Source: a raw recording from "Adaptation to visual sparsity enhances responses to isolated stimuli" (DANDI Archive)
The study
The authors image genetically targeted motion-vision neurons in the optic lobe of living, head-fixed female Drosophila (2-7 days old) by two-photon microscopy while the fly views light and dark patterns. The optic lobe has repeating columns, neighbours serving neighbouring points of the visual field, and separate ON (brightening) and OFF (darkening) pathways. The study asks whether and how responses depend on stimulus sparsity, i.e. whether contrast changes are rare and isolated or dense.

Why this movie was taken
It is one of many recordings across cell types, not chosen for what it shows, and may be uneventful. Mi1 neurons (ON-pathway medulla cells) express GCaMP6f (brighter = more calcium; listed genotype +;UASGC6f;R19F01). Top: fluorescence. Bottom: difference from each pixel's median in this clip (grey none, white brighter, black dimmer). One optical plane; 195 frames, each averaging 4 raw frames, about 0.31 s apart, 0 to 59.69 s, starting 5.8 min into a 7 min recording (stated 13 frames/s; the file also carries a conflicting 3). Stimulus identity and times, and scale, are not recorded. Background subtracted, smoothed, fixed contrast; the processing for this clip added no motion or bleaching correction. Speckle is photon noise; paired black and white edges may be tissue motion, faint stripes stray stimulus light. The picture may be rotated or mirrored.

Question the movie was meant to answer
Does calcium in Mi1 neurons change during visual stimulation, and if so when, where and in which direction?

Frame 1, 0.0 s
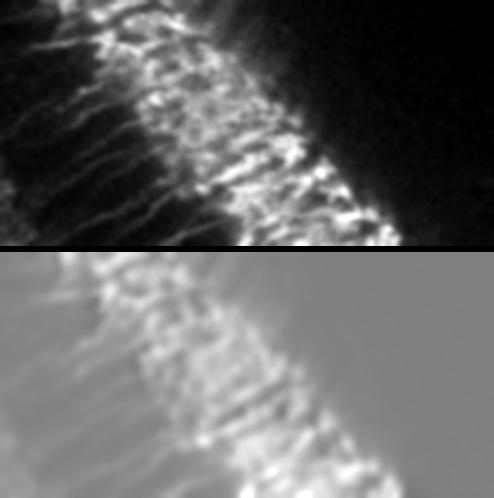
Mi1 neurons are columnar ON-pathway interneurons, about one per medulla column, so their array maps the fly's visual field. Photoreceptors release histamine when light increases, which hyperpolarizes lamina neurons such as L1. L1's glutamate normally inhibits Mi1, so brightening relieves that inhibition. Mi1 depolarizes, calcium enters its arbors, and the cell excites ON-motion detectors such as T4. Here GCaMP6f reports that calcium, and the experiment asks whether it depends on rare or dense contrast changes.

The densely labelled band is a layer of Mi1 arbors from many neighbouring columns, packed side by side. The thin, roughly parallel processes leaving one side are probably single-column neurites running to another layer, perhaps the faint patch at the edge. I can't tell which medulla layers these are from one plane.

The array begins with calcium apparently high: nearly every arbor, and several neurites more weakly, is above its clip median. The excess is strongest toward the two ends of the band, while a few strips in between sit near or below median. Such breadth would fit a shared response to widespread brightening, but later bleaching or a drift in focus would also make the first frame look bright. The coming frames must show whether this signal falls and recovers.

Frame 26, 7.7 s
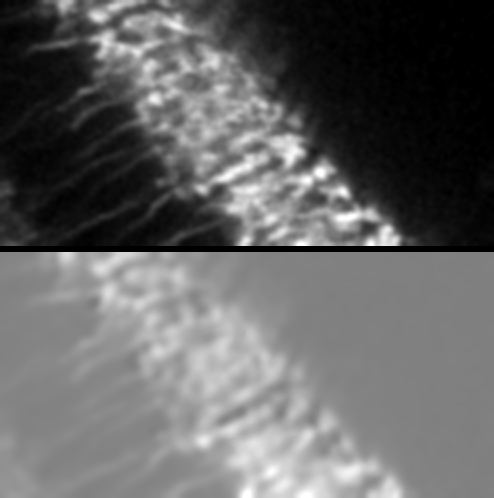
The Mi1 array holds its high signal for nearly eight seconds, with the same arbors bright and the same strips near median, and no column or group of columns visibly rises or falls on its own. The whole band loses only about 5% by 7.7 s, about evenly along its length and too little to call a response.

This persistence makes a single brief flash an unlikely cause, because GCaMP6f would have faded after it. Sustained high calcium remains possible: in other recordings Mi1 peaks at a light step and then settles within about 2 s to a plateau that lasts as long as the light, supported mainly by GABA receptors alongside the faster glutamate-gated channels (PMC6845231). Calcium could therefore be held up by steady light, or by flicker too fast for these averaged frames to resolve. The slow, even loss, about half a percent per second, could be mild bleaching or slight adaptation.

Around 3.7 s the arbors and neurites blur together and are sharp again by 5.2 s. The brain probably moved briefly, so this is not a calcium event.

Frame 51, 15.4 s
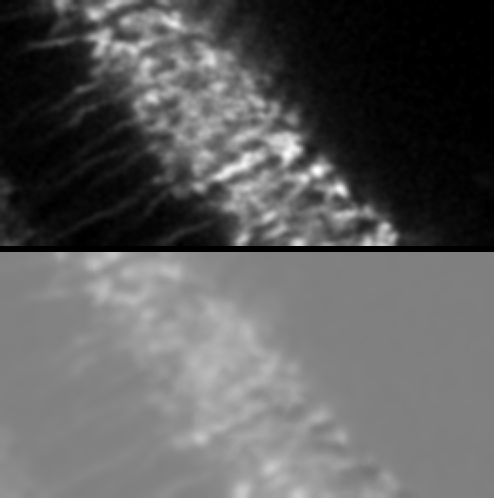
Calcium appears to fall across the Mi1 array. The arbors hold their high level until about 11.7 s, then lose about a fifth of their signal on average by 13.5 s and level off. Arbors at the end of the band with the terminal cluster begin to fall first and lose most, over a third, some to around their median, while the middle stays modestly above. The neurites dim even more, by over a third.

Bleaching cannot do this: the array had been losing only about half a percent per second, then loses roughly ten per cent per second for under two seconds and stops. The arbors stay sharp in the same pattern and move very little sideways, so a focus change is less likely, though a small axial shift remains possible. A few bright mid-band strips lose only about a tenth while their neighbours fall, which argues against a uniform loss of excitation.

A likely cause is that light dimmed or a sustained stimulus ended: L1 depolarizes, releases more glutamate and inhibits Mi1 again. The uneven loss could reflect columns viewing different parts of the scene, but without stimulus times this is a guess.

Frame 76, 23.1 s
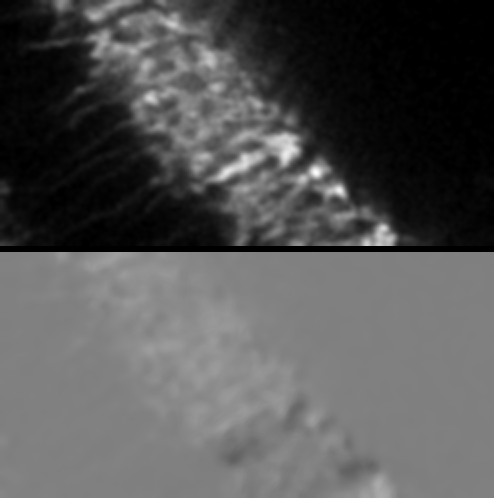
Mi1 signal keeps falling across the array, mostly gradually, with a slightly quicker step between 17.8 and 19.1 s. By 23.1 s most arbors are only just above their median, and none shows a distinct rise and decay. The change is uneven: near the end of the band that had already dimmed most, a few arbor patches go below median from about 19 to 20 s, while the terminal cluster at the very end becomes brighter than median. The brightest strips change least, and several thin neurites almost vanish.

The loss now runs at about 2% per second over most of the band and faster near the terminal cluster. That is several times the half percent per second seen before 11.7 s, so bleaching under constant illumination can account for only part of it. It is also too slow to be GCaMP6f decay after a single light offset, so calcium would have to be falling slowly, perhaps because Mi1 adapts or excitation declines. The arbors keep their pattern, but the terminal cluster brightens as the tissue shifts sideways, so a slow tilt through the plane may contribute. Falling calcium and axial drift cannot be separated here.

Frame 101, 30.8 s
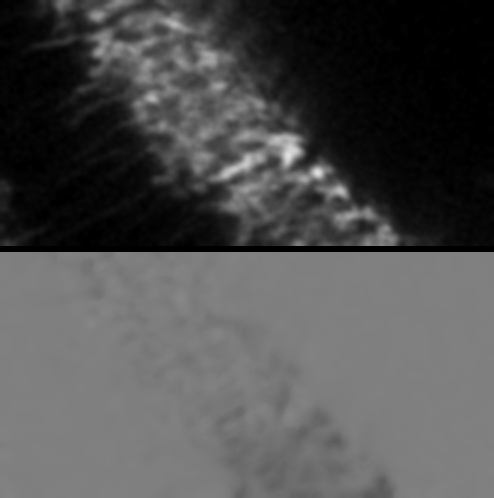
The Mi1 array keeps losing signal slowly, and no column shows a distinct calcium transient. Over most of the band the arbors slip from just above their median to about median by 28 to 30 s, and slightly below by 30.8 s. A steady decline would cross its median near mid-clip, as it does here, so this crossing marks no special moment for the cells. Toward the end that dimmed first, the few low patches merge by 25.5 to 27.1 s into a broad region below median, while the brightest strips there stay prominent. One arbor patch in that region, on the neurite side, stops falling at about 27 s and creeps back up while the opposite half of the band still declines, which neither bleaching nor a uniform loss of input would produce.

The terminal cluster goes from above median to below at 27.1 s, back above at 28.3 s and below again at 30.8 s. It lies at the edge of the imaged field, and its brightness follows the small sideways shifts of the tissue, so movement probably explains these swings better than repeated excitation. The overall decline still outpaces the loss seen in the first 11 seconds, so bleaching explains only part; a gradual fall in Mi1 calcium and slow axial drift both remain possible.

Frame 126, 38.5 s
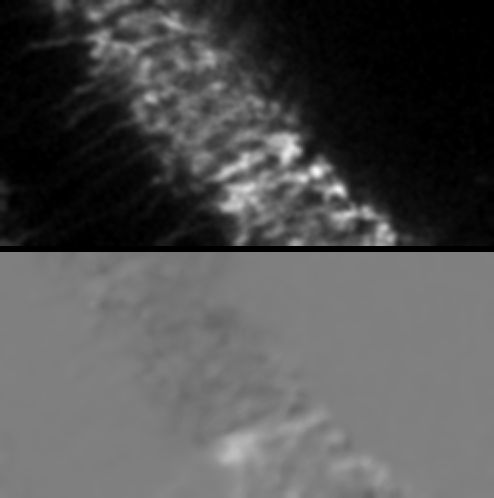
A small group of Mi1 cells now shows the first distinct local calcium rises of the clip. One arbor patch, on the side of the band where the neurites emerge, had been climbing slowly. It jumps by over a third by 34.5 s, is nearly back to its earlier level at 36.0 s, rises slightly at 36.3 to 36.6 s, and then climbs again to a similar peak at 37.8 to 38.5 s. The last rise also includes a strip crossing the band and some arbors toward the terminal cluster, while most other columns stay slightly below median.

Bleaching cannot cause this, and movement is unlikely: the arbors stay sharp, the patch is bright when the tissue sits slightly to either side of its usual position, and a faint neurite beside it seems to brighten with it, as expected if calcium rises through whole cells. Fading within about 1.5 s fits GCaMP6f. Probably local brightening relieved inhibition of these columns more than once, though the stimulus is unknown.

The terminal cluster's rise at 36.3 to 37.2 s coincides with displacement, so it remains ambiguous; its earlier swings may have been partly calcium too.

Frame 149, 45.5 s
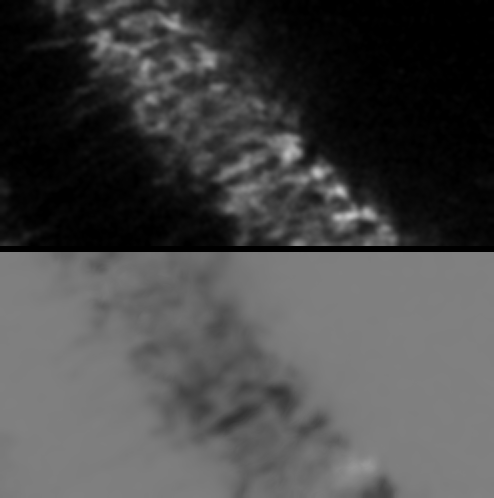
Calcium rises across a block of Mi1 columns, then signal drops across most of the array. The patch on the neurite side of the band dips near 40.0 s, then stays high with small fluctuations from about 41 to 44 s. At 43.1 to 43.7 s its neighbours join it: arbors from the patch to near the terminal cluster brighten together by about a third, as do neurites beside them, while the rest of the band hardly changes. Their stepwise recruitment, with little displacement, fits calcium entering more columns as light reaches more of the visual field. The patch's peaks since 34.5 s are irregularly spaced, so they do not show a rhythm.

The array then loses over a quarter of its signal between 44.0 and 45.5 s, deepest mid-band, and the neurites fade. The fall is staggered: the block and the mid-band drop by 44.3 s, while the opposite end of the band still holds and declines only afterwards. Bleaching is too slow for this. The tissue shifts at 44.3 s but is back by 45.2 s while the signal stays low, so displacement explains little. Widespread darkening that reaches columns in turn and restores their inhibition is the better guess. A patch near the terminal cluster stays above median while its neighbours dim.

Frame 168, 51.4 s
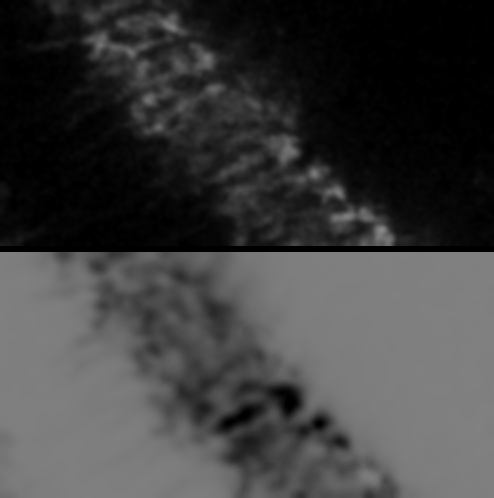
A wave of calcium runs along the Mi1 array, the strongest response so far. After the band sinks further to 46.8 s, arbors and neurites at the end far from the terminal cluster brighten first, at 47.1 s. Arbors in the middle follow at 47.4 s, gaining up to about two thirds, and by 47.7 s the block of columns beside the terminal cluster has more than doubled within one averaged frame, while the columns that rose earlier are already dimming. The block loses half its excess in roughly half a second and most of it by 48.6 s, as expected from GCaMP6f after a brief rise.

The tissue had moved at 46.5 s but lies close to its usual position throughout the wave, and no tilt would light up successive columns and let each decay behind it. Because neighbouring columns serve neighbouring points of the visual field, the likeliest cause is a bright edge or bar moving across the view, releasing each column from inhibition in turn.

From 48.6 to 51.4 s nearly all arbors dim progressively to their lowest level, losing about another third. Arbors by the terminal cluster flicker above median around 50 s, when the tissue is displaced. The slow loss may be calcium still settling, with some drift or bleaching.

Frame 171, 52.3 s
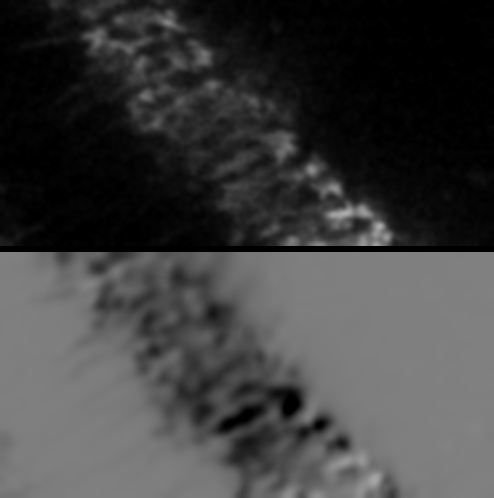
Mi1 arbors in and around the terminal cluster brighten abruptly, while the rest of the array stays at its low level. The cluster first dims slightly to 52.0 s, then within one averaged frame rises above both its 51.4 s level and its median. Several arbors beside it, at the edge of the imaged field, appear bright at the same moment. The strongly dimmed mid-band strips show no comparable gain.

A jump within 0.3 s is fast enough for GCaMP6f, so local brightening may have released these columns from L1's inhibition. But the whole band shifts and sharpens at 52.3 s, moving toward the neurite side and carrying previously unseen tissue into the field. This explains some of the new edge arbors, and a tilt could also have brought the cluster into focus. The cluster's own arbors do gain brightness, so sideways movement alone is not enough. Calcium is plausible but not established; a decay with the tissue held still would support it.

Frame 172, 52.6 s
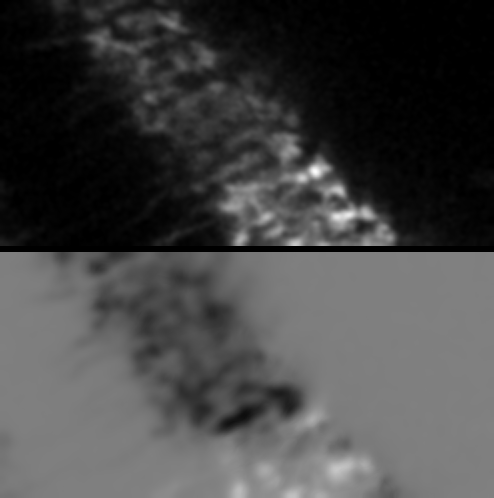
Calcium rises sharply in the block of neighbouring Mi1 columns beside the terminal cluster, the same block that responded at 47.7 s. Within one averaged frame, its arbors brighten two- to threefold across the full width of the band, from the neurite side, near where the earlier local rises occurred, to the opposite edge. Neurites leaving this block brighten as well. The gain shrinks toward the mid-band and is absent from the rest of the array.

The band also shifts back slightly, away from the neurite side, but the gain is just as large once the arbors are lined up with their earlier positions, so movement explains little of it. Probably light increased over one part of the visual field, relieving inhibition of these columns together.

The outermost cluster arbors had already brightened at 52.3 s and now hold their level while the columns next to them rise. Activity is therefore probably passing from column to column, starting at the terminal cluster, the end that responded last at 47.7 s. That would be the reverse of the earlier wave, as an edge moving the other way would cause, and it makes a calcium contribution at 52.3 s more likely.

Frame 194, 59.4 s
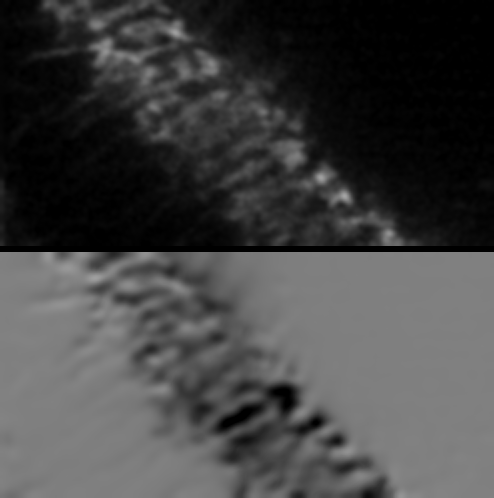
The calcium wave travels on from the block of Mi1 columns into the rest of the array. At 52.9 s the block is already fading while mid-band arbors rise by up to about 80%, and at 53.2 s the far end of the band gains up to about half as the mid-band dims. Neurites along the band brighten in the same order. The passage from terminal cluster to far end takes about 0.9 s and runs opposite to the wave at 47.1 to 47.7 s, so it cannot be a fixed difference in response delay between columns. It fits a bright edge or bar crossing the view in the other direction. The block loses half its excess in roughly half a second and sits below its median by 54.8 s, at about the same low level as the rest.

From 54.8 to 58.2 s the array is quiet, apart from swings in the outermost terminal arbors when the tissue moves. The tissue then shifts away from the neurite side by 58.5 s, with little change in brightness. At 59.4 s, with almost no further shift, arbors brighten across the band, most at the end far from the terminal cluster, where neurites also gain. Since the rise comes after the shift and is graded along the band, a shared calcium rise is likely, though refocusing could contribute.

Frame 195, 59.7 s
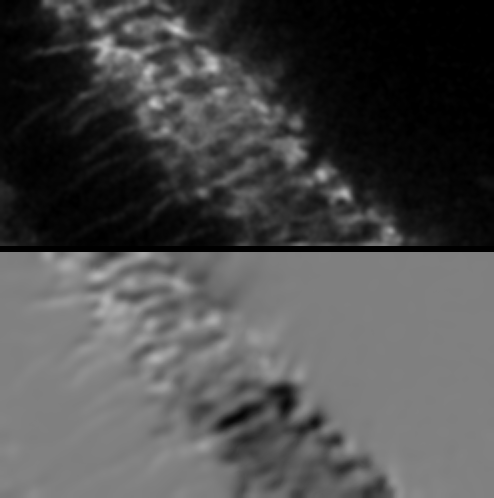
Calcium probably rises in turn through many Mi1 columns as the clip ends. The far end of the band, which had already begun to brighten at 59.4 s, gains another 35 to 45%. Within the same averaged frame, arbors from there toward the middle rise more steeply, some nearly doubling, and many reach or pass their median. A row of thin neurites that were faint or invisible stands out. The gain then tapers: the deeply dimmed mid-band strips rise modestly, and the end with the terminal cluster gains only about a tenth to a fifth and stays below median.

This is the order seen at 47.1 to 47.4 s, when the far end led and the middle followed, so a bright edge again moving from that side of the view is a likely cause. A moderate shift of the tissue accompanies this frame, and refocusing could bring some neurites into the plane, but the graded, repeated order makes refocusing alone a weaker explanation. The clip stops before any decay or any arrival at the terminal cluster, and without stimulus times this remains a likely calcium event, not a demonstrated visual response.

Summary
Mi1 neurons repeat about once per medulla column. Light reduces L1's glutamate release, and glutamate- and GABA-gated channels together turn this into an ON response in Mi1 (PMC6845231), which excites ON-motion circuits. GCaMP6f reports the resulting calcium in a layer of packed arbors with single neurites leaving one side.

The array stayed bright until about 11.7 s, lost about a fifth of its signal by 13.5 s, then declined slowly. A small group of columns near the terminal cluster rose irregularly from 34.5 s, joined by a whole block at 43.1 to 43.7 s. The array then lost over a quarter of its signal by 45.5 s. From this low state it gave the clearest responses. At 47.1 to 47.7 s a rise ran along the band toward the terminal cluster, where the block more than doubled. At 52.3 to 53.2 s a second rise ran the opposite way. Each faded within about two seconds. At 59.4 to 59.7 s a third rise began at the far end, in the order of the first, and the clip ended.

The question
Yes, Mi1 calcium very probably changes, although the movie cannot tie any change to a stimulus, because stimulus times are missing. The best evidence is upward and brief: two waves that cross the visible band in about 0.6 to 0.9 s in opposite directions, each column rising within a frame or two and decaying behind the wave. Movement, bleaching or a fixed delay between columns cannot easily produce that. The local rises from 34.5 s are also likely calcium. The array-wide falls at 12 to 13.5 and 44 to 45.5 s are downward and far too fast for bleaching; they are probably reduced calcium, as when light dims, though an axial shift is not fully excluded. Another Mi1 fly from this study holds a high plateau for tens of seconds and drops from it in a similar way. The slow decline is too fast and too variable in rate to be bleaching alone; falling calcium and axial drift cannot be separated. The rise at 59.7 s has no recorded decay. The movie cannot test sparse versus dense stimulation.

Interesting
1. Calcium swept along the columns one way at 47.1 to 47.7 s and the other way at 52.3 to 53.2 s. Because columns map the visual field, moving bright edges or bars in opposite directions are the simplest explanation. I am confident of the order, but unsure of the stimulus. Similar sweeps appear in another Mi1 fly. Stimulus logs and receptive-field maps would test this.

2. The sharp waves appear only after the array has fallen to a low level; while it was high, little distinct activity was seen. Sustained light or dense flicker may hold Mi1 near a plateau that hides further rises, or the stimulus may simply have changed. Presenting the same edge on bright and dark backgrounds would decide.

3. At 59.7 s the far end of the band recovers to about 60% of its starting signal, while the end with the terminal cluster stays near a third. The third wave may simply not have reached that end yet, which would make this a matter of timing, not regional bleaching. The next second of the recording would show whether the terminal cluster follows.

